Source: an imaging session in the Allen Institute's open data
# VIP cells in two visual areas favour the same familiar picture

VIP interneurons in visual cortex are usually described as reporters of the animal's state: they follow running and arousal, and they signal that something unexpected has happened without saying what. In this mouse they also depended strongly on which picture was being shown. Of eight thoroughly familiar photographs, the same one gave the highest activity in 58 of 76 cells, across two areas and every depth recorded. Yet each flash of that picture pushed the population down. The preference was a raised level of activity that lasted through both the flashes and the blank gaps between them.

There was a second surprise. When the mouse resumed running during the pictures, VIP cells in primary visual cortex rose at once, while those in the neighbouring higher area waited about a second, typically until just after a jump of the eye. Both results come from an animal that gave up its task after about a quarter of an hour and kept running, so they mostly describe an active mouse that was no longer working for water.

## The circuit and the experiment

VIP cells, named for the vasoactive intestinal peptide they make, are inhibitory neurons concentrated in the upper layers of cortex. Other work has established that they mainly inhibit somatostatin interneurons, which inhibit the dendrites of excitatory cells. Active VIP cells can therefore release excitatory cells from inhibition. Somatostatin cells inhibit VIP cells in return, so the two types form a seesaw. Strong visual patterns tip it towards somatostatin cells, whereas weak patterns and running favour VIP cells (Millman and colleagues, eLife, 2020).

The mouse was a seven-month-old male whose VIP cells carried the calcium indicator GCaMP6f. A two-photon microscope followed 31 cells in primary visual cortex (V1), at depths of 150 and 225 micrometres, and 45 in the lateromedial area (LM), at 75 to 300 micrometres, about eleven times a second. Activity is given as ΔF/F, the percentage by which fluorescence exceeds a cell's quiet level during the task. "Inferred firing" is a rougher estimate, based on the sudden rises in fluorescence.

For an hour, a photograph appeared for a quarter of a second, followed by half a second of grey. It repeated several times and then changed to another, and licking at the change earned water. Occasionally a flash was left out. The mouse had seen these eight pictures in 53 earlier sessions, but omissions in only two. Five minutes of grey came before and after the task, and a short film closed the session. Pictures are named here by their catalogue numbers.

After five free rewards, the mouse caught only 15 of 77 changes in the first 17 minutes of the task and none of the remaining 252. It ran for 88% of the task, and its overall mean speed was 22 cm/s.

## Familiar pictures hold VIP cells down

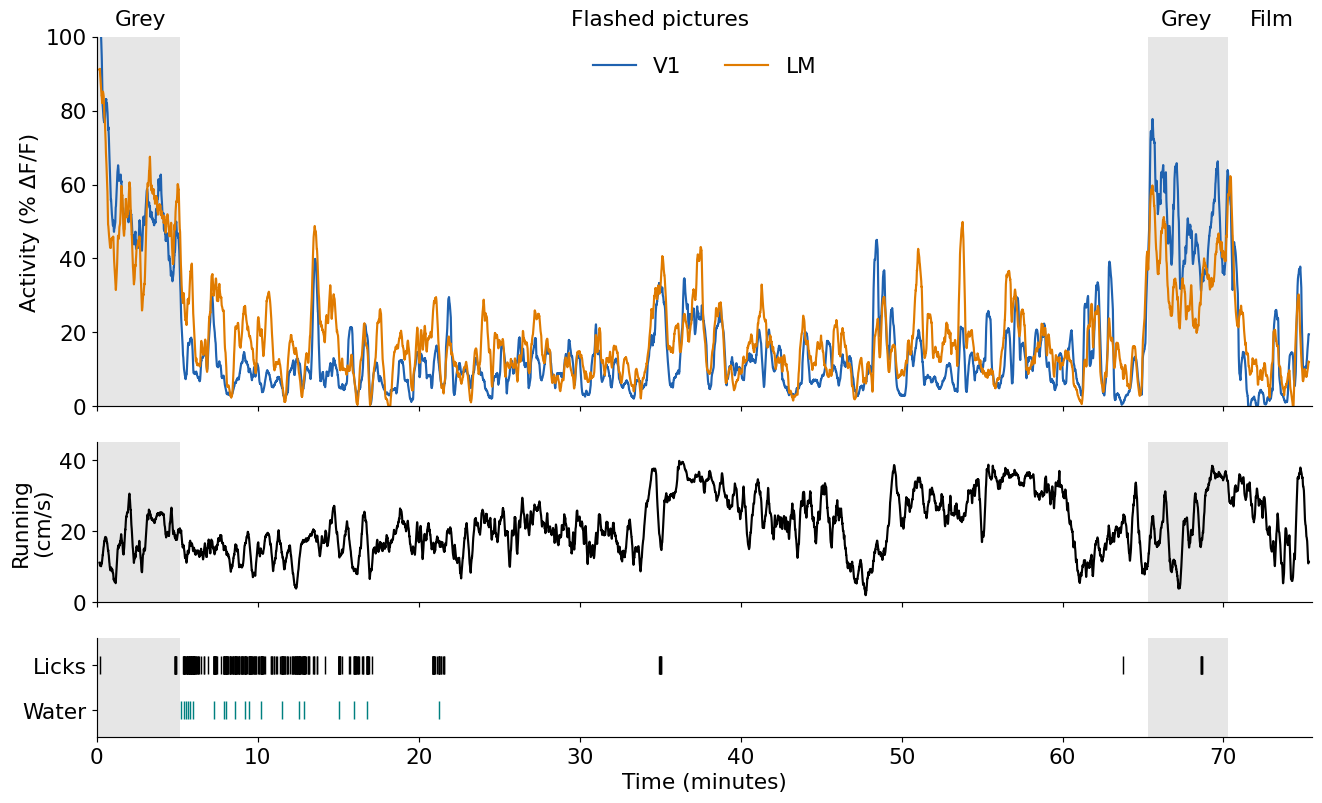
*Mean VIP activity in each area, with running, licking and rewards. The task began at minute five. Activity follows what is on the screen and hardly registers the end of licking.*

VIP cells were far more active when there was nothing to see than during the pictures. On the grey screen, V1 cells averaged 50% ΔF/F and LM cells 42%. During the flashed pictures they averaged 12% and 16%. Sixty-six of the 76 cells both fell when the pictures began and rose when they ended. The gap remained at matched running speeds. It also appeared at both ends of the session, although the pupil was about a fifth wider at the end, so neither bleaching nor a drift in arousal explains it.

The same suppression worked flash by flash. Fluorescence climbed through each grey gap and turned downward within about a tenth of a second of picture onset. Inferred firing during the flash was 47% of that just before it. Forty-six cells were reliably pushed down by a repeated picture, and seven were pushed up.

This rhythm is known for familiar pictures, whereas novel pictures drive VIP cells (Garrett and colleagues, eLife, 2020). The likely brake is visually driven somatostatin cells, which were not recorded here. Patterns could also excite these VIP cells. Within a second of the film's opening, activity leapt from 40% to 135% in V1 and from 36% to 103% in LM. It averaged 56% and 52% over that first 30-second showing, then 10% and 12% over the nine repeats. The very first flash of the task also raised activity briefly. That resembles a rapid loss of novelty, but each was a single event that came straight after five minutes of grey.

## The picture sets the level, even between flashes

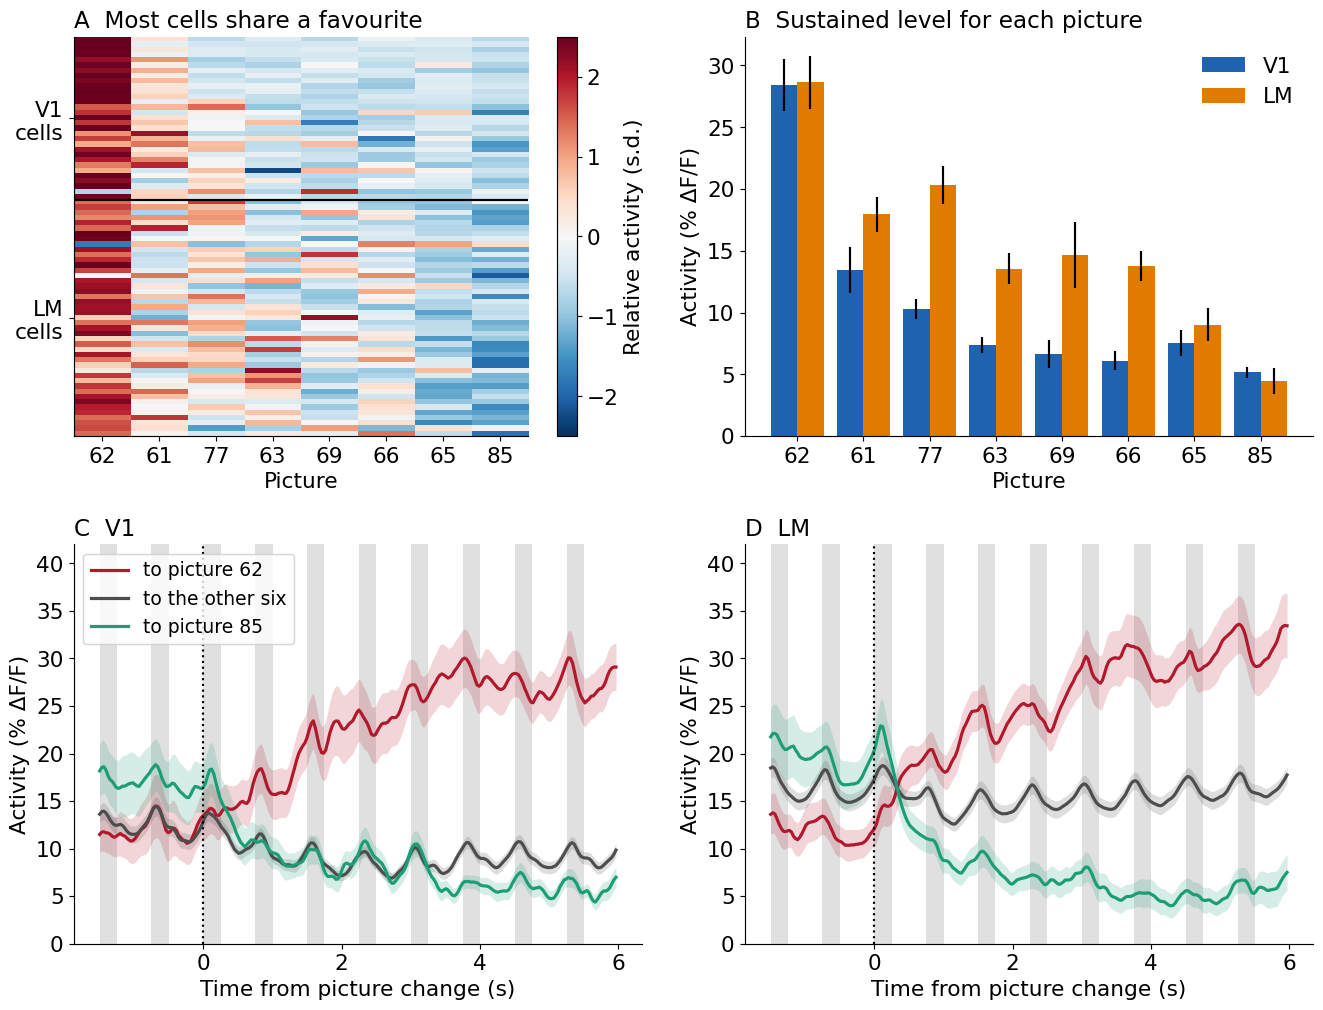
*A: each row is one cell's activity across the eight pictures. B: population means, from the fifth flash of a run onward. C and D: activity after a change of picture. Grey bars mark flashes; error bars and shading are standard errors.*

While picture 62 was repeating, V1 cells settled at 28% ΔF/F, against 8% for the other seven pictures together and 5% for picture 85. LM cells settled at 29%, against 13% and about 5%. Picture 62 ranked first for 27 of 31 V1 cells and 31 of 45 LM cells; chance would give one cell in eight. In V1, all 42 runs of picture 62 exceeded the median for runs of the other pictures. The areas differed in the rest of the ranking: V1 singled out one picture, while LM had a more graded order, with picture 85 lowest for 25 of its cells.

In all, 73 cells distinguished the pictures better than shuffled labels allowed. Picture identity explained 45% of the variation in V1 population activity from one run of flashes to the next, and 30% in LM. From the fifth flash onward, the pattern across cells during one flash and its gap identified the picture 72% of the time in held-out stretches of the session, where guessing gives 12.5%. A little screen light leaked into the recording during flashes, but the gaps alone still gave 67%. The profile across pictures was nearly the same in the two halves of the session, with correlations of 0.97 in V1 and 0.87 in LM.

The mouse did run faster during picture 62 than during picture 85, at 25 against 18 cm/s. At matched speeds, however, V1 still gave 34% against 6%. Allowing for speed, pupil size, eye position and elapsed time left the picture effect intact. The tissue surrounding the cells differed between these two pictures by less than 2 percentage points, far too little to account for it.

The preference was not an ordinary visual response. Each flash of picture 62 roughly halved inferred firing in both areas, and 64 cells stayed below their grey-screen level while it repeated. What set it apart was higher firing throughout the cycle. Just before a flash, V1 cells fired three to six times as much as with any other picture, and during the flash they fired about six times the average for the others. In LM the advantage was a little over twofold at both moments. Fluorescence took about four seconds to reach its new level. Inferred firing was already raised in the first cycle, so part of that slow climb is probably calcium accumulating.

One explanation is that picture 62 applies a weaker brake, though it could instead supply more lasting excitation. It may have little contrast in the part of the scene these cells serve, which would fit the known preference of VIP cells for weak stimuli. So many cells would then agree because they look at much the same place. This is a guess, since neither the pictures themselves nor the cells' receptive fields were available. If it is right, cortex serving another part of the scene should favour a different picture.

## The response to a missing picture depends on which is missing

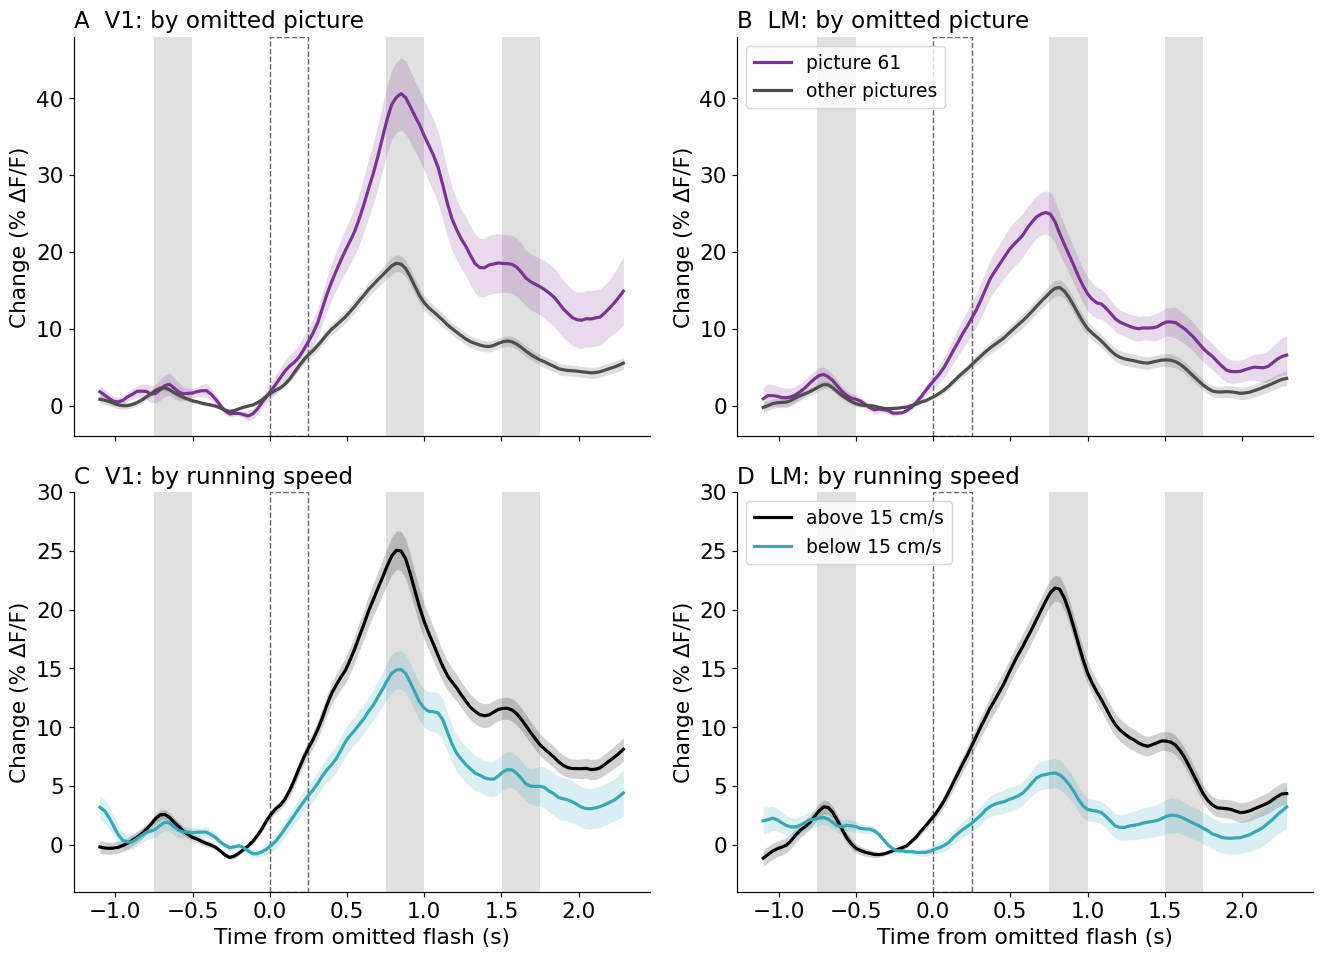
*Activity around an omitted flash (dashed box), relative to the preceding gap. Top: split by the picture being repeated. Bottom: split by running speed around the omission.*

When a flash failed to appear, the climb that normally ends at picture onset carried on until the next flash cut it off. Across 197 omissions, V1 cells gained 18 percentage points and LM cells 14. Seventy-one cells rose reliably and none fell. The ramp did not need the mouse to be working: it averaged 17 points in V1 and 12 in LM during the first 17 minutes, and 18 and 14 afterwards.

Such ramps are a standard result. Published analyses of this task describe them as carrying no information about the omitted picture (Najafi, Russo and Lecoq, iScience, 2025). Here they carried some. Omitting picture 61 raised V1 activity by 31 points, twice the 15 points for other pictures; in LM the figures were 22 and 12. The V1 value was 32 in the first half of the session and 31 in the second, and running speed was unremarkable during this picture. Picture identity explained about a sixth of the variation in ramp size in each area. The picture with the largest ramp was not the one with the highest sustained level: picture 62 gave an ordinary V1 ramp of 16 points, though in LM it came second, with 19.

Activity during the omission identified the missing picture 44% of the time. Most of that information was inherited, because activity just before the omission already gave 41%. The rise alone gave 25%, still above all of 100 shuffles, and inferred firing alone gave only 18%. The evidence is thus firmer for a ramp whose size depends on the picture than for a detailed representation of what was expected.

No prediction is needed to explain this. An omission is a longer stretch of grey, and these cells prefer grey to repeated pictures. At the top of the ramp, 58 cells were still below their level on a steady grey screen, though fluorescence lags behind firing and could hide a brief overshoot. Each picture could leave behind its own mixture of fading inhibition and excitation, which the long gap exposes. Electrical recordings in the same task likewise found visual cortical firing to ramp through omissions without interruption (Nitzan and Buzsáki, Science Advances, 2025).

The ramp was also larger when the mouse ran. Above 15 cm/s it reached 20 points in V1 and 18 in LM; below that speed it reached 12 in V1 and only 5 in LM. The stronger dependence in LM concerned speed around the omission itself. When omissions were sorted by speed over the preceding second and a half, slow running roughly halved the ramp in both areas alike.

## V1 cells rise as running resumes, and LM cells follow later

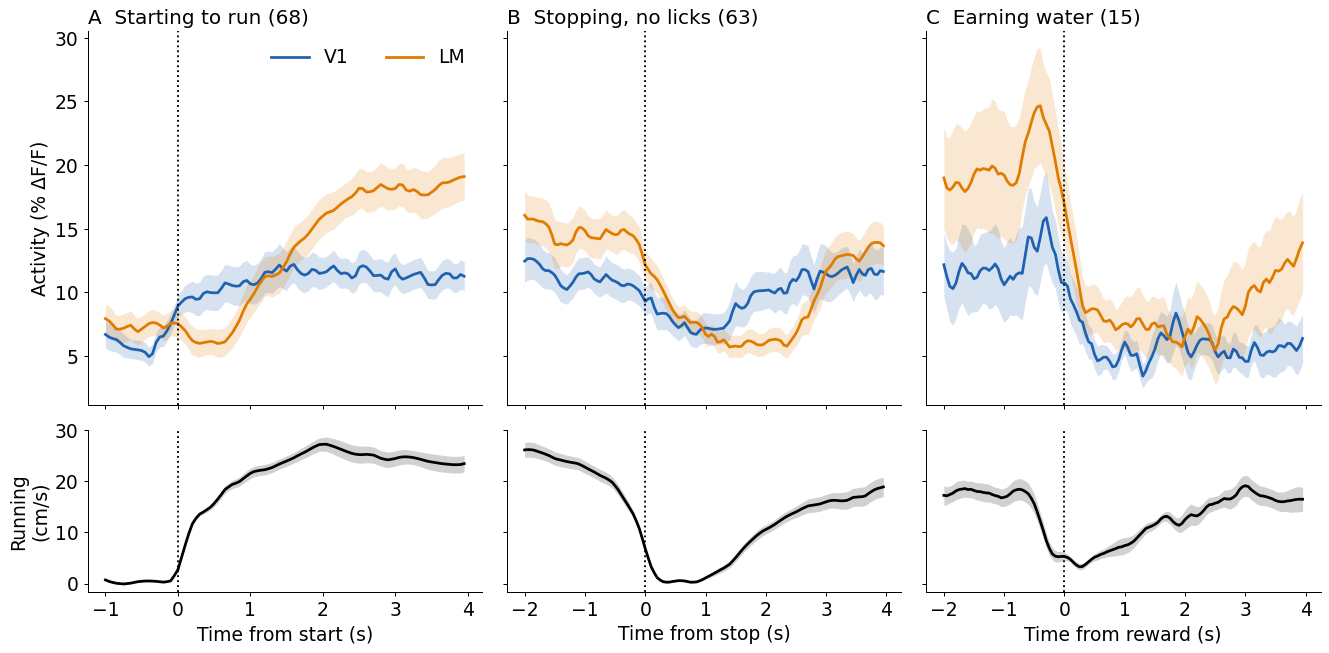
*Mean VIP activity (top) and running speed (bottom) around starts, stops and earned rewards. The number of events is in brackets.*

The mouse started running 68 times during the task, after pauses that typically lasted under two seconds and at no particular point in the flash cycle. V1 cells began to rise a few tenths of a second before the wheel gathered speed and were halfway to their running level at the moment of the start. LM cells stayed flat or dipped for about 0.7 seconds. They reached halfway 1.5 seconds after V1 cells did, with a 95% confidence interval of 0.9 to 1.8 seconds.

The split followed area and not depth. Both V1 planes reached halfway within 0.2 seconds of the start, and all four LM planes took at least 1.25 seconds. In the first 0.7 seconds, 30 of 31 V1 cells were above their resting level, against 19 of 45 LM cells. Inferred firing rose severalfold in V1 over that early period and hardly changed in LM. The few starts during the grey screen and film, however, showed no consistent V1 lead.

Although late, the LM response was the larger one. Both areas sat near 7.5% ΔF/F when the wheel was nearly still. Above 20 cm/s, V1 reached 13% and LM about 20%. LM also came in sooner when the mouse accelerated briskly, at 1.2 seconds against 1.65 for slow starts, whereas V1's timing hardly changed.

The eye moved along with the legs. Before about two-thirds of starts it jumped sideways, roughly 0.4 seconds ahead of the wheel. After most starts it jumped back, typically 0.6 seconds in, as the mouse picked up speed. LM cells began to climb about 0.2 seconds after that return, whether it came early or late. V1 cells rose early with or without the first jump and ignored the second. In 15 cases where the eye jumped away while the mouse kept running, LM activity fell by 10 points and V1 activity by 3. Over the whole task, eye position predicted LM activity as well as running speed did.

One possibility is that these V1 cells receive a fast signal tied to the launch of movement, such as acetylcholine or input from motor-related cortex. The LM cells may need sustained, fast running, or they may be following the eye and the shifted view it brings; this session cannot separate the two. The brain also shifts when running begins, but movement in depth should brighten some cells and dim others, and nearly all V1 cells brightened. With one site per area, the difference could belong to these two patches and not to V1 and LM as wholes.

## A minority of cells answer a change

Against the general suppression, 25 cells responded more to a changed picture than to a repeated one in the first few tenths of a second, when none responded reliably less. Twenty were in LM, which is 44% of its cells, against five, or 16%, in V1. Most of these responses were small, a few percentage points.

The clearest was an LM cell at 150 micrometres. It began to rise within about a tenth of a second of a change and gained 12.5 points, against under 2 for a repeat. It responded to changes into seven of the eight pictures, and still gained 11 points after the mouse had quit. It also broke with the majority by being most active during picture 69. This cell and a second in the same plane responded when the old picture returned after an omission, about three times as strongly as to an ordinary repeat. That points to excitatory input which tires with repetition and recovers with rest, so that a change and a pause have similar effects.

The same plane held the opposite extreme: a cell that gained 87 points on an average omission, eight times the median cell, and had no reliable response to changes. Neighbouring VIP cells can thus weight visual excitation and release from suppression very differently. Whether they are different molecular subtypes is unknown.

## Licks were not foretold, and activity fell as the mouse slowed to drink

VIP population activity gave no detectable warning of a lick. On 71 repeated flashes that drew a mistaken lick, activity around flash onset was indistinguishable from that on 807 flashes that drew none, once picture, speed, pupil and timing were allowed for. Before correct licks, which came about 0.55 seconds after the change, both areas showed a brief bump. It was not reliably larger than on missed changes from the same period, although 15 successes make a weak test.

Around an earned reward, activity fell from 11% to 6% in V1 and from 19% to 7% in LM. Sixty-nine cells were lower on average, six of them reliably, and none rose reliably. This contrasts with the cortex-wide activation of VIP cells by reward that was reported in mice learning an auditory task (Szadai and colleagues, eLife, 2022). But this mouse slowed sharply before the water arrived, and 63 stops without licking produced a fall that could not be told apart from it, from 15% to 7% in LM. Stopping may be explanation enough. A long-expected reward in a barely motivated animal may simply add little.

## What this suggests about the circuit

In this one mouse, VIP activity behaved like a standing drive, higher during running and cut back by each familiar picture to a degree that depended on the picture. The grey-screen plateau, the climb between flashes and the omission ramp can all be read as one recovery, allowed to proceed for different lengths of time. A minority of cells, mostly in LM, added a brief visual response when the picture changed.

If VIP cells disinhibit their neighbours as other work indicates, then the state of local inhibition when a picture arrives depends on which picture came before, and it can differ between two adjacent visual areas for about a second as the mouse sets off and shifts its gaze. Neither consequence was measured here. Both would need somatostatin and excitatory cells recorded alongside the VIP cells.

